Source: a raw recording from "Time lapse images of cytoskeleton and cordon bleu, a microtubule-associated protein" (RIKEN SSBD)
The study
The authors ask how microtubules affect condensate formation and actin assembly by the actin nucleator Cobl (cordon-bleu) at epithelial junctions. They use cultured cells and, as here, cell-free assays with purified proteins.

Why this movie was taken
It is one of a set of TIRF assays of actin with or without Cobl and taxol-stabilized microtubules. This one is the control with neither. There are no cells. Rabbit skeletal muscle actin (1 µM, 20% Alexa Fluor 488-labelled; grey) was mixed as monomers into polymerization buffer with 0.5% methylcellulose at room temperature, on glass coated with inactivated (NEM) myosin to tether filaments. Concentrations are from the general protocol. Single panel, 0.16 µm per pixel, field 82 µm; 91 frames, 10 s apart, 0 to 15 min. The delay between mixing and the first frame is unknown. TIRF shows only what lies close to the glass. Images are lightly smoothed with one fixed contrast (gamma 0.85), without bleach or drift correction; brightness cannot be compared with other movies.

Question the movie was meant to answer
Without Cobl or microtubules, do actin filaments form under these conditions, and if so how many, when and how fast do they grow?

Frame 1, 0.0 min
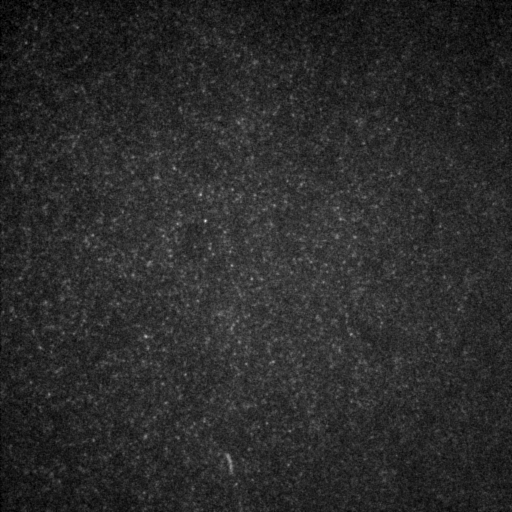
This is actin assembling on its own, with no cells, Cobl or microtubules. Monomers must first come together as dimers and trimers that usually fall apart before a fourth subunit stabilises them, so spontaneous nucleation is rare at 1 µM. Once a nucleus survives, elongation is favourable: in other assays with muscle actin, barbed ends add roughly 10 subunits per second per µM, or about 1.5 µm per minute here, while pointed ends grow much more slowly. NEM-myosin holds filaments to the glass without moving them, and methylcellulose crowds them down into the TIRF layer. The experiment asks how many filaments this intrinsic pathway yields, the baseline for judging nucleation by Cobl.

At this moment almost all the actin is still unassembled. A diffuse haze and faint specks fit labelled monomers in solution or stuck to the glass, though some specks could be small oligomers or aggregates, which a still frame cannot separate. One short, slightly curved filament, about 3.5 µm long or some 1,300 subunits, already lies near the lower edge of the field. At the expected rate it would have needed about two minutes, so it probably nucleated before recording began, or grew from a carried-over fragment.

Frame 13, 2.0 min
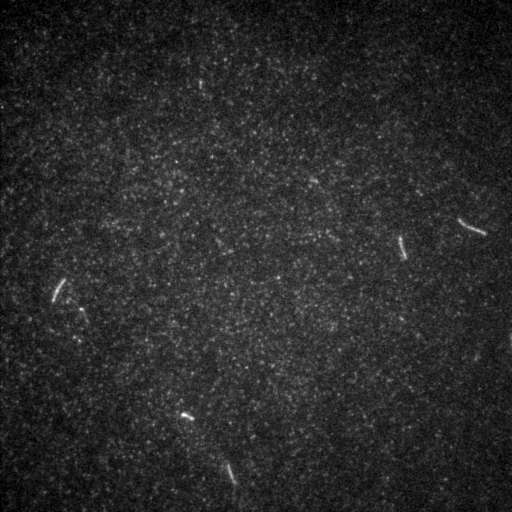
Filaments that formed out of view, probably in solution, are now reaching the surface. Five are clear, against one before, and most of the newcomers appeared already 3.5–5 µm long between views 20 s apart. Growth at about 1.5 µm per minute would add only 0.5 µm in that time, so these are arrivals rather than nucleations in place, and the rising count reports capture as well as nucleation.

Attachment is loose. The lower filament and the short one (about 2 µm) changed orientation repeatedly while staying nearly in place, as thermal swivelling about one or a few NEM-myosin tethers would produce. On the right, one wandered and was lost from its place before two others appeared nearby.

Elongation looks slow. The lower filament, if the same one, is still about 3.5 µm, and the left one stayed near 4 µm over its last minute. The two-minute age I estimated earlier therefore looks too short. Poorly competent monomers, capped barbed ends or carried-over fragments could each explain this.

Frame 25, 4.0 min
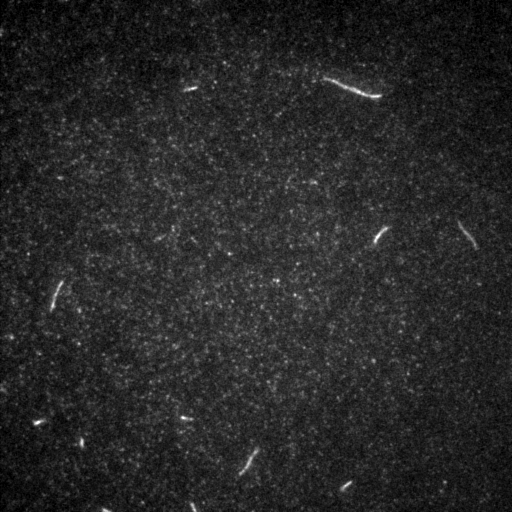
Actin is now growing at the glass as well as landing there, and about a dozen filaments are visible, two cut off by the lower edge of the field. The lower filament, which swivels but holds its place, lengthens from about 3.5 to 5 µm. The left one gains nearly 1 µm, and the short upper one goes from roughly 1.3 to 2.2 µm. That corrects my suggestion of nearly stalled ends: these add about 0.4–0.8 µm per minute, still below the textbook rate. The far-right filament, swinging about one fixed end, and the short lower filament barely lengthen, so some ends may be capped.

Capture continues. The longest filament appeared between views 20 s apart, already about 9.5 µm, then gained almost nothing over a minute. It probably formed in solution, perhaps by end-to-end annealing, or was a carried-over fragment. By contrast, the lower-right filament first appeared as a speck and reached about 2 µm within a minute, as a newly formed filament would, though landing of a short one fits too.

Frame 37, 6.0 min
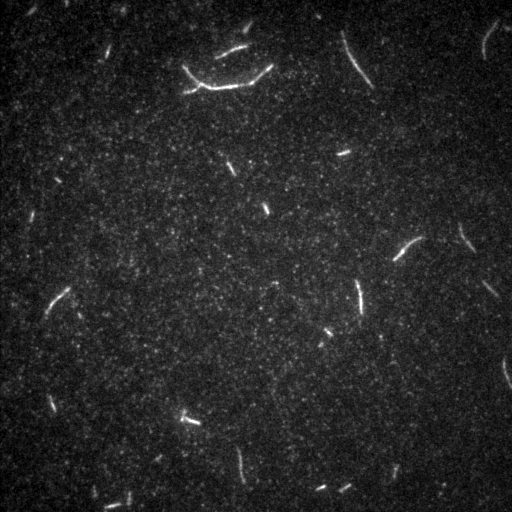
The filament population is now filling mainly by capture, with slow elongation beneath it. Roughly 30 filaments or segments are visible against about a dozen. A curved filament about 16 µm long arrived between views 20 s apart, so most of it must have assembled, or annealed, out of view, or been carried over. It then bent and shifted but barely lengthened. Capture is often reversible: several short filaments in the centre appeared and were lost within 20–40 s, so the count probably overstates new nucleation.

Growth among the persistent filaments is uneven. Over two minutes the left one gained about 1.2 µm and the lower one about 0.7 µm, or roughly 0.6 and 0.35 µm per minute, while the far-right one stayed near 5.2 µm. The lower-right filament has also stayed near 2 µm, so landing now fits better than my suggestion that it had newly formed.

The upper short filament now meets the long one, making a fork. With no branching factor listed, and the long filament having landed beside it, this is probably overlap.

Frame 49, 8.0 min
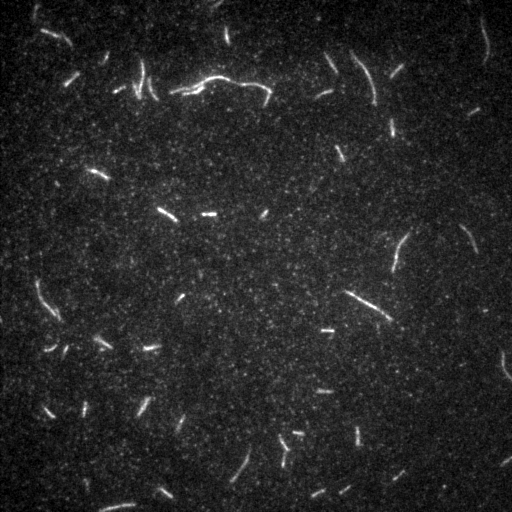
Actin is still both elongating at the glass and arriving from solution. The visible population has risen from about 30 to about 50, mostly filaments of 2–4 µm. One nearly 4 µm long appeared left of centre between views 20 s apart, too fast for nucleation in place. More filaments have therefore probably formed in solution, but new capture alone would also raise the count.

Elongation remains slow and uneven. The left filament and one right of centre, now about 7 and 9 µm, each add roughly 0.5 µm per minute. The latter seemed only 5–6 µm when it first arrived, but one end was still fading out of the TIRF layer, so its apparent jump is mostly settling. Its neighbour stays near 7 µm, the lower filament has almost stopped near 6 µm, and the far-right one holds 5.3 µm, consistent with capped or poorly growing ends. Because some ends keep their earlier rate, monomer supply does not yet seem limiting. The long filament's main span stays near 17 µm, and a hook appearing at its right end within 20 s is probably a bend or a contacting neighbour.

The fork is overlap: its short arm separated from the long filament, then came back alongside it, unlike a stable branch.

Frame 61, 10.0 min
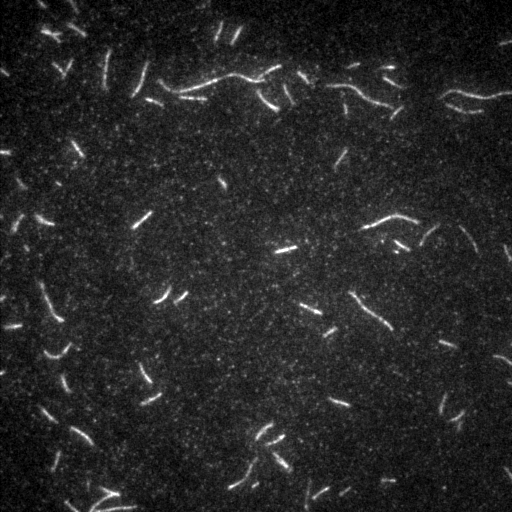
Filaments are still accumulating mainly by landing, with modest growth at the glass. The visible population has risen from about 50 to roughly 75, mostly 2–4 µm long. Between views 20 s apart, one filament at least 10 µm long appeared at the upper right edge and another of about 9 µm appeared right of centre. Both must have assembled, or annealed, out of view.

Among followed filaments, the straight one right of centre gains only about 0.5 µm (to 9.4 µm). The left one shows no clear gain near 7.5 µm, and the far-right one stays at 5.2 µm. Growth therefore remains uneven; with so few filaments measured, this does not establish monomer depletion.

The long filament's hook was probably a neighbour touching its end: 10 s later a separate piece of about 3 µm lay just beyond the tip, and the long filament kept its 17 µm. Its own right end then swept downward and straightened, as a flexible polymer with a loosely held end would. At lower left, two short segments became one continuous 5–6 µm arc that persisted. End-to-end annealing is possible, but one filament whose middle was initially above the TIRF layer would look the same.

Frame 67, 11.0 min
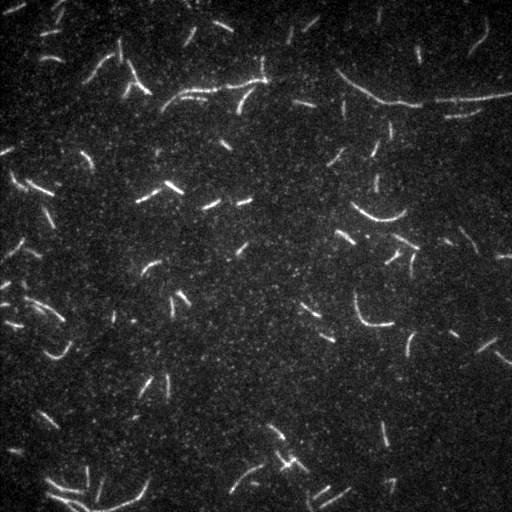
Filaments are probably now also lengthening by joining end to end. The upper-right filament held near 11.5 µm for about 20 s, with a segment of roughly 3 µm lying just beyond its tip; within 10 s the two formed one line of about 15 µm that then bent and shifted together for 30 s. Subunit addition would need roughly 130 per second, more than ten times the textbook rate, so annealing fits best, though overlapping ends held together by methylcellulose crowding could look alike.

Monomer addition is modest elsewhere: the two 9–10 µm filaments right of centre gain at most about 0.5–1 µm, and the left (7.5 µm) and far-right (5 µm) ones none. Both longer filaments flex freely, one into a hook, whereas the lower-left arc keeps its shape, probably pinned at several tethers.

The count rises modestly, from about 75 to 85–90, while many short filaments shift or exchange within 10–20 s. A fork in the centre separated within 10–20 s, so it was again contact, not branching.

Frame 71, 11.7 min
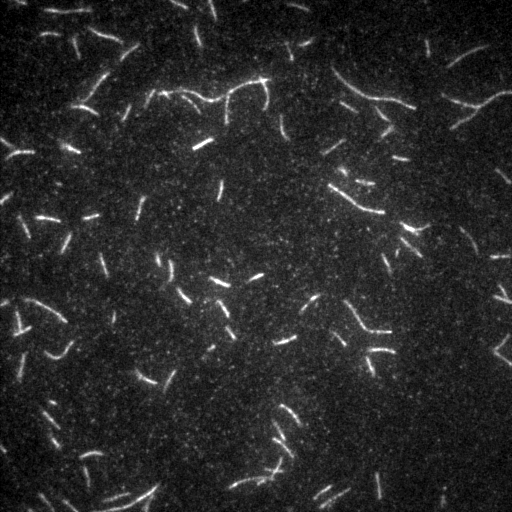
Actin keeps accumulating at the glass, although single filaments lengthen too slowly to see over these 40 s. The visible population has reached about 95, and the total length of filament in view rises from roughly 370 to 435 µm. Landing probably supplies most of that. Most 2–4 µm filaments change position or angle every 10 s, so identities are often lost, as expected when weak NEM-myosin tethering balances release and recapture in the crowded layer.

Filaments that can be followed hardly grow: the long one stays near 18 µm while its middle buckles, the two right of centre near 10 µm and the far-right one near 5 µm. The left gains at most 0.5 µm, within measurement error. At a few tenths of a micrometre per minute, ends would add too little in 40 s to detect.

The upper-right filament remains continuous at about 15 µm while flexing, which strengthens the case for annealing. By contrast, a filament right of centre briefly seemed 13 µm long, then returned to 10 µm within 10 s, so a neighbour had only touched its end. Side arms along the long filament also shift and swing, unlike fixed branches.

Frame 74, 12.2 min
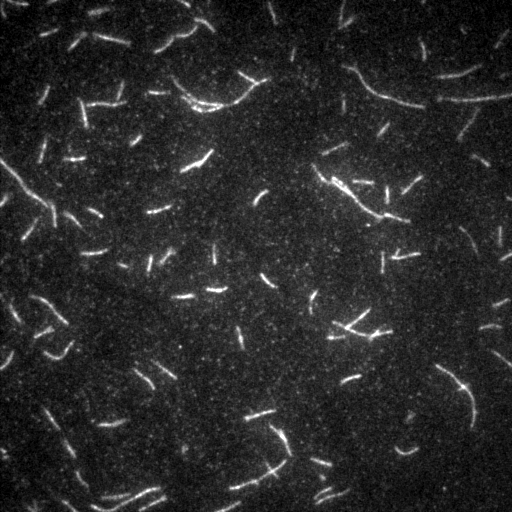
Long filaments keep landing on a surface layer that is still filling. One about 12 µm long appeared at the lower right within 10 s and stayed while bending, and another, at least 10 µm and cut off by the field edge, appeared at the far left in the last 10 s. Neither could have elongated in place that fast, so actin in solution still holds long filaments, whether grown, annealed or carried over. These arrivals lift the visible filament length to about 455 µm, with some 95 filaments in view.

Among filaments that can be followed, the long one (18 µm), the left one (7.5 µm) and the far-right one (5 µm) show no clear gain over these 30 s.

Contacts between filaments are frequent. Two or three neighbours lie alongside the long filament, and a 10 µm one right of centre now has short segments at both ends, making an 18 µm line. As the partners have just arrived, this may be touching rather than annealing. The annealed candidate at the upper right remains continuous at 15 µm, while the nearby right-edge fork has come apart, again ruling out a fixed branch.

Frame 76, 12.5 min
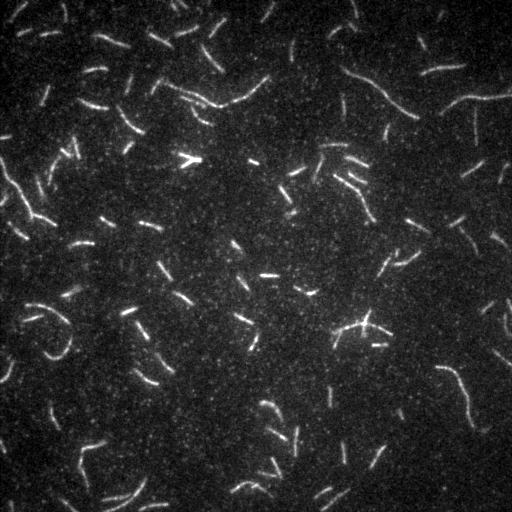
Actin is sorting brief contacts from lasting joins, while more filaments settle on the glass. Several apparent long filaments were lines of short ones. The 18 µm line right of centre came apart within 10 s, leaving its roughly 10 µm core, so last note's touching reading holds. A 10–13 µm line near the top edge broke into separate 3–4 µm pieces. A 6 µm rod left of centre separated into two filaments of about 3 µm, which then met again as a V.

Crowding by methylcellulose probably promotes these side-by-side and tip contacts, but thermal motion undoes them. The side arm near the long filament's right end also left within 20 s, another overlap rather than a branch.

By contrast, the upper-right filament still bends as one continuous 15 µm piece, as annealing would predict. The lower-right filament holds near 12 µm and the far-right one near 5 µm. About 100 filaments are now visible; no followed one lengthens measurably, but 20 s is too short to exclude slow elongation.

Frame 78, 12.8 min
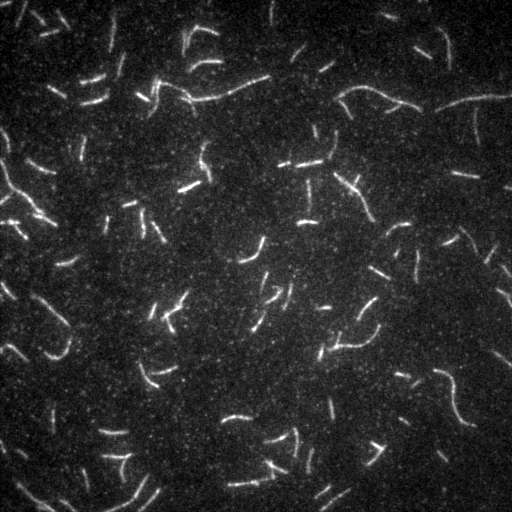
Actin shows no measurable elongation of single filaments over these 20 s, while contacts keep forming and breaking. The long filament (18–19 µm), upper-right (15 µm), lower-right (12 µm) and far-right (5 µm) filaments keep their lengths within error, and about 100 filaments are visible. Twenty seconds of textbook growth would add only about 0.5 µm, so slow elongation could still be hidden.

Most apparent joins again prove temporary. The V left of centre opened end to end, then its filaments parted. A line of about 14 µm near the lower edge formed and broke within 20 s. The arm crossing the filament at lower right of centre left its middle, so that cross was also overlap.

A 6 µm rod near the centre appeared within 10 s, then bent without breaking. It may have landed whole or joined from two 2–3 µm neighbours; their identities were lost. The upper-right filament still flexes as one piece, continuing to favour annealing, while the 10 µm filament right of centre barely moves, probably pinned by several NEM-myosin tethers.

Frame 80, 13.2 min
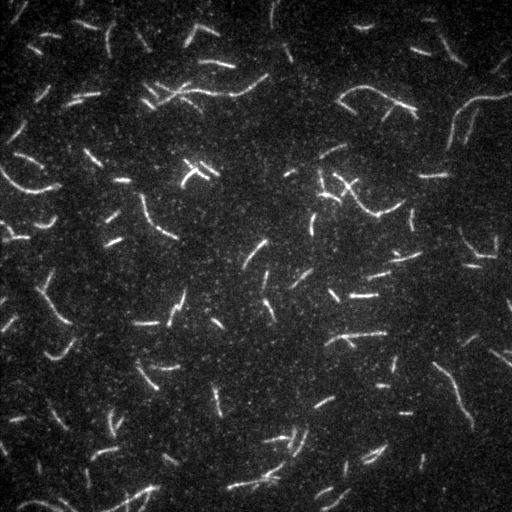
Actin filaments keep meeting end to end in the crowded surface layer, and followed ones do not otherwise lengthen measurably in these 20 s. Left of centre, two separate filaments of about 5 and 4 µm became one bent line of nearly 10 µm within 10 s. At the right edge, a short segment of about 3 µm lay just beyond the free end of a filament with 12.3 µm in view; 10 s later the segment was gone and the filament showed about 15.5 µm, close to the sum. Both could be annealing, although the right-edge filament might also have slid in from outside the field, and earlier contacts broke within 10–20 s, so they need to persist first. The 10 µm filament right of centre now runs into a 4 µm neighbour at a kink, probably touching again.

Contacts also came apart: at far left, a line shed its end segment, leaving a flexing piece of about 10 µm. Below right of centre, a side arm moved from one flank of its filament to the other, so it was no fixed branch.

The central 6 µm rod straightened without breaking, supporting one continuous filament. The long (about 19 µm), upper-right (15 µm) and lower-right (12–13 µm) filaments show no clear gain, and about 100 filaments are visible.

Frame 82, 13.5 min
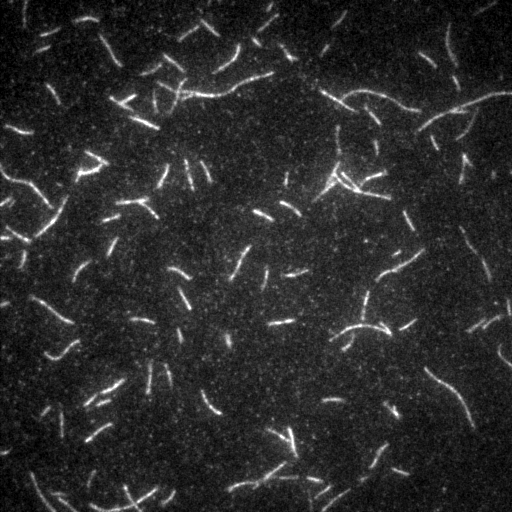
Thermal motion is undoing most of the recent end-to-end contacts between actin filaments, while the surface layer continues to fill slowly. The bent 10 µm line left of centre crumpled at its joint within 10 s, and is now two arms of about 5 and 4 µm with one tip overshooting the other, so my annealing suggestion there weakens in favour of overlap. The 4 µm neighbour right of centre left its 10 µm partner within 10 s, confirming touching. The right-edge candidate keeps its visible length of about 15–16 µm after 20 s, so it has already outlasted most contacts.

New alignments replace the lost ones: the far-right 5 µm filament now lines up with a neighbour that lay across its lower end 10 s ago, and an 8 µm line at far left may combine two 4–5 µm filaments. Both probably reflect crowding until they persist.

The upper-right filament, by contrast, straightens as one visible piece of 15–16 µm, still consistent with annealing. The long (19 µm) and lower-right (12–13 µm) filaments keep their lengths, and roughly 105 filaments are now visible.

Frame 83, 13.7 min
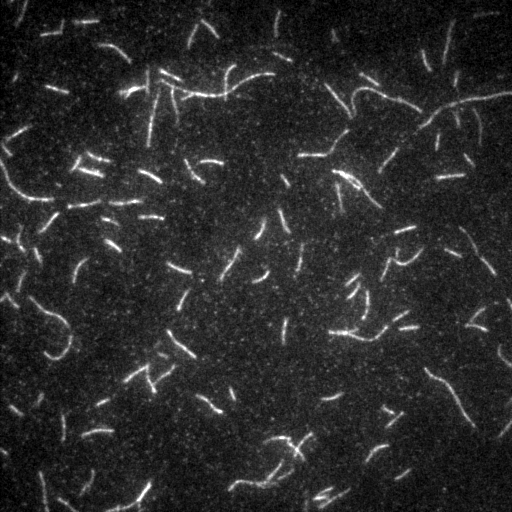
Actin filaments continue to exchange partners through thermal motion, with no measurable lengthening of followed filaments over these 10 s. The pair left of centre has parted into separate pieces of about 5.5 and 4 µm, which argues against the annealing I suggested there earlier. The 8 µm line at far left also seems to have separated into filaments of about 4 and 5 µm, as expected for touching tips.

New candidates appear. At lower left, an 8 µm filament and the nearby arc now form one hooked line of about 16 µm, close to their summed lengths. A 9 µm line below the long filament's left end probably combines two shorter neighbours, though it could have landed whole. Both must persist before annealing is favoured. The far-right alignment has survived, so it remains unresolved.

A curved filament has swung down across the long filament, another overlap rather than a branch. The long (19 µm), upper-right (15–16 µm) and lower-right (12–13 µm) filaments keep their lengths, and about 105 filaments are visible.

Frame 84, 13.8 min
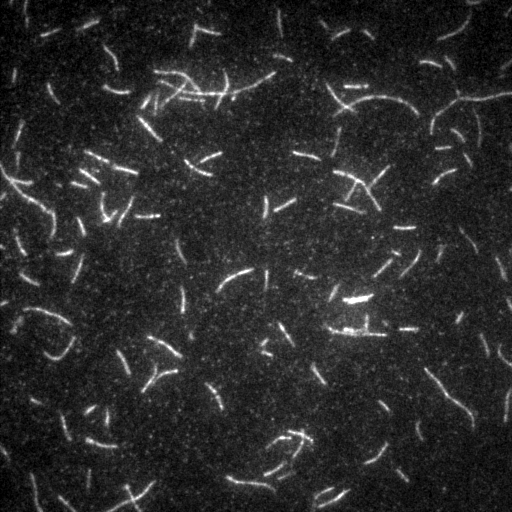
Thermal motion is pulling apart most of the recent tip-to-tip contacts between actin filaments. The 16 µm hooked line at lower left has split back into pieces of about 8 and 6 µm, the far-right alignment has opened, and the 9 µm line below the long filament has gone, with shorter pieces in its area. Touching therefore fits these better than annealing. Elongation nevertheless continues slowly in places: compared with 11 min ago-zero views at the same spot three minutes earlier, the lower-left arc is about 1 µm longer and the left filament above it about 0.7 µm longer, or roughly 0.3 µm per minute.

New contacts include side-by-side ones. Right of centre, a thick, bright rod about 4.5 µm long lies where separate 2–4 µm filaments were, probably two or more aligned by methylcellulose crowding. The far-left filament seems about 3 µm longer, but a neighbour near its end has vanished, so contact is likely. The right-edge filament now bends sharply where a short filament meets it, making a three-armed contact that need not be a branch.

The upper-right filament remains one 15 µm arch, still consistent with annealing. The long (19 µm) and lower-right (12–13 µm) filaments keep their lengths, and about 110 filaments are visible.

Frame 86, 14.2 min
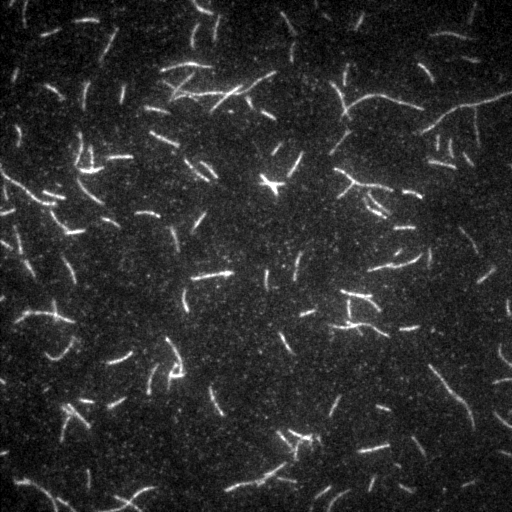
Thermal motion keeps rearranging actin contacts, while new filaments go on settling. The thick rod right of centre has opened into at least two filaments, confirming reversible side-by-side alignment rather than stable bundling, as expected of weak methylcellulose crowding. Near the centre, two short filaments seem to have met at their tips, then crossed within 10 s as a bright X. Left of centre, a roughly 12 µm chain formed and broke apart within 20 s, and the far-left filament has shed its extra end, returning to about 11 µm.

The right-edge filament straightened as the short filament at its kink left, so that three-armed contact was not a branch. A separate thin arm still hangs against or near it. Its visible 15–16 µm now flexes as one piece, strengthening the case for annealing there, although the original joint cannot be identified and sliding in from outside the field is not excluded.

The central 6 µm rod drifted sideways intact, supporting one filament. The long (19 µm), upper-right (14–15 µm) and lower-right (12–13 µm) filaments show no clear change over these 20 s, and about 112 filaments are visible.

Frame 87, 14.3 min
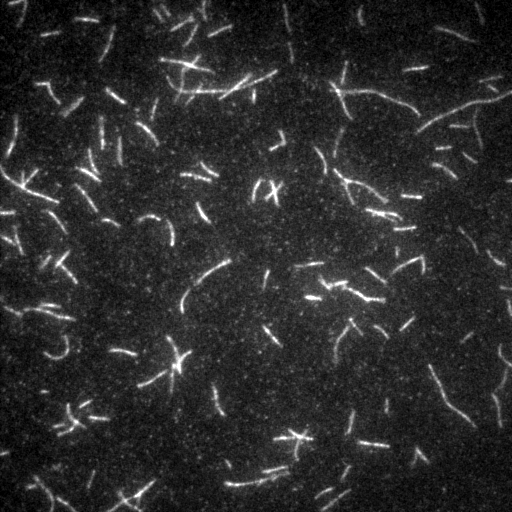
Thermal motion keeps reshuffling the actin contacts. At textbook rates, elongation would add only about 0.25 µm in these 10 s, so it would be hidden in any single filament. The upper-right filament (about 15 µm) has moved its left end along the neighbour it crosses. Right of centre, the side arm on the 10 µm filament has swung from one slant to the other as its junction shifted. Both are mobile overlaps, not fixed branches. The central X has loosened, with a curved filament now lying free beside it.

New contacts form as fast: two short filaments now meet the far-left filament as a V, and two pieces left of centre (about 6.5 and 3.5 µm) line up as a curve of 11–12 µm. Faintness at their joint favours touching over annealing.

The right-edge filament stays continuous at about 16 µm, with its thin arm still against or very near it. The long (19 µm) and lower-right (12–13 µm) filaments keep their lengths. About 115–120 filaments are now in view, clearly more than the 85–90 of 11 min, so the surface layer has not reached a plateau.

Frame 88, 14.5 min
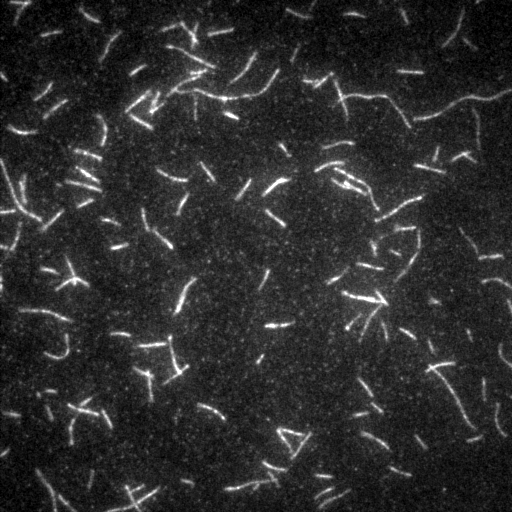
Thermal motion is dispersing most actin contacts, and no followed filament lengthens measurably over these 10 s. The central X has come apart into separate short filaments. The 11–12 µm curve left of centre has also broken up, leaving one clear piece of about 6.5 µm there, so touching fits better than annealing. A filament that overlapped the right half of the long one now lies clear of it, and the side arm right of centre has swung almost parallel to its 10 µm partner. Neither behaves like a fixed branch.

The right-edge filament (16–17 µm) undulates as one piece with a visible gap to its thin arm, which supports annealing and shows that the arm was not a branch. The upper-right filament stays connected at about 14 µm despite a sharp new bend. A roughly 4–5 µm filament now crosses the upper end of the lower-right one, whose own span stays near 12 µm. The lower-left hook keeps its shape, probably through several NEM-myosin tethers. About 120 filaments are visible.

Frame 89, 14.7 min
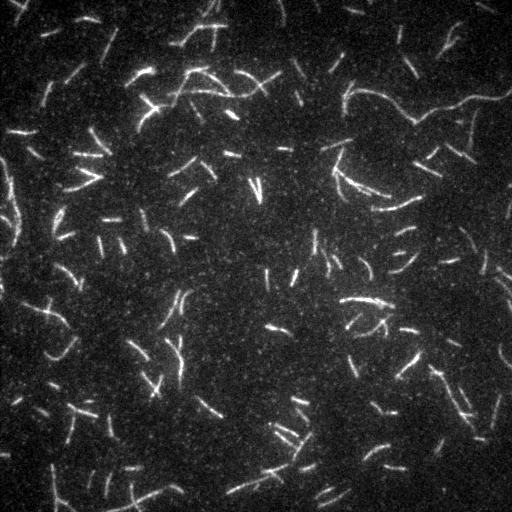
Actin filaments are still trading tip and side contacts by thermal motion, with no measurable lengthening of followed filaments over these 10 s. The most striking contact joins the two longest annealing candidates. The upper-right filament (about 14 µm) and the right-edge one (16–17 µm), whose ends already lay within about 1 µm of each other, now form a line of about 31 µm. A sharp V at the join makes touching as likely as annealing, so it must persist and bend as one.

At the lower edge, a filament seems about 4 µm longer, with a kink where the extra piece begins. Subunit addition is far too slow, and a short neighbour close by before has probably swung into contact. The triangle at lower centre has opened, and a curved filament now crosses the right end of the long one.

The lower-left hook, which I called firmly pinned, has opened as one arm swung outward, so that arm is loosely held. The long (19 µm) and lower-right (12 µm) filaments keep their lengths, and just over 120 filaments are visible.

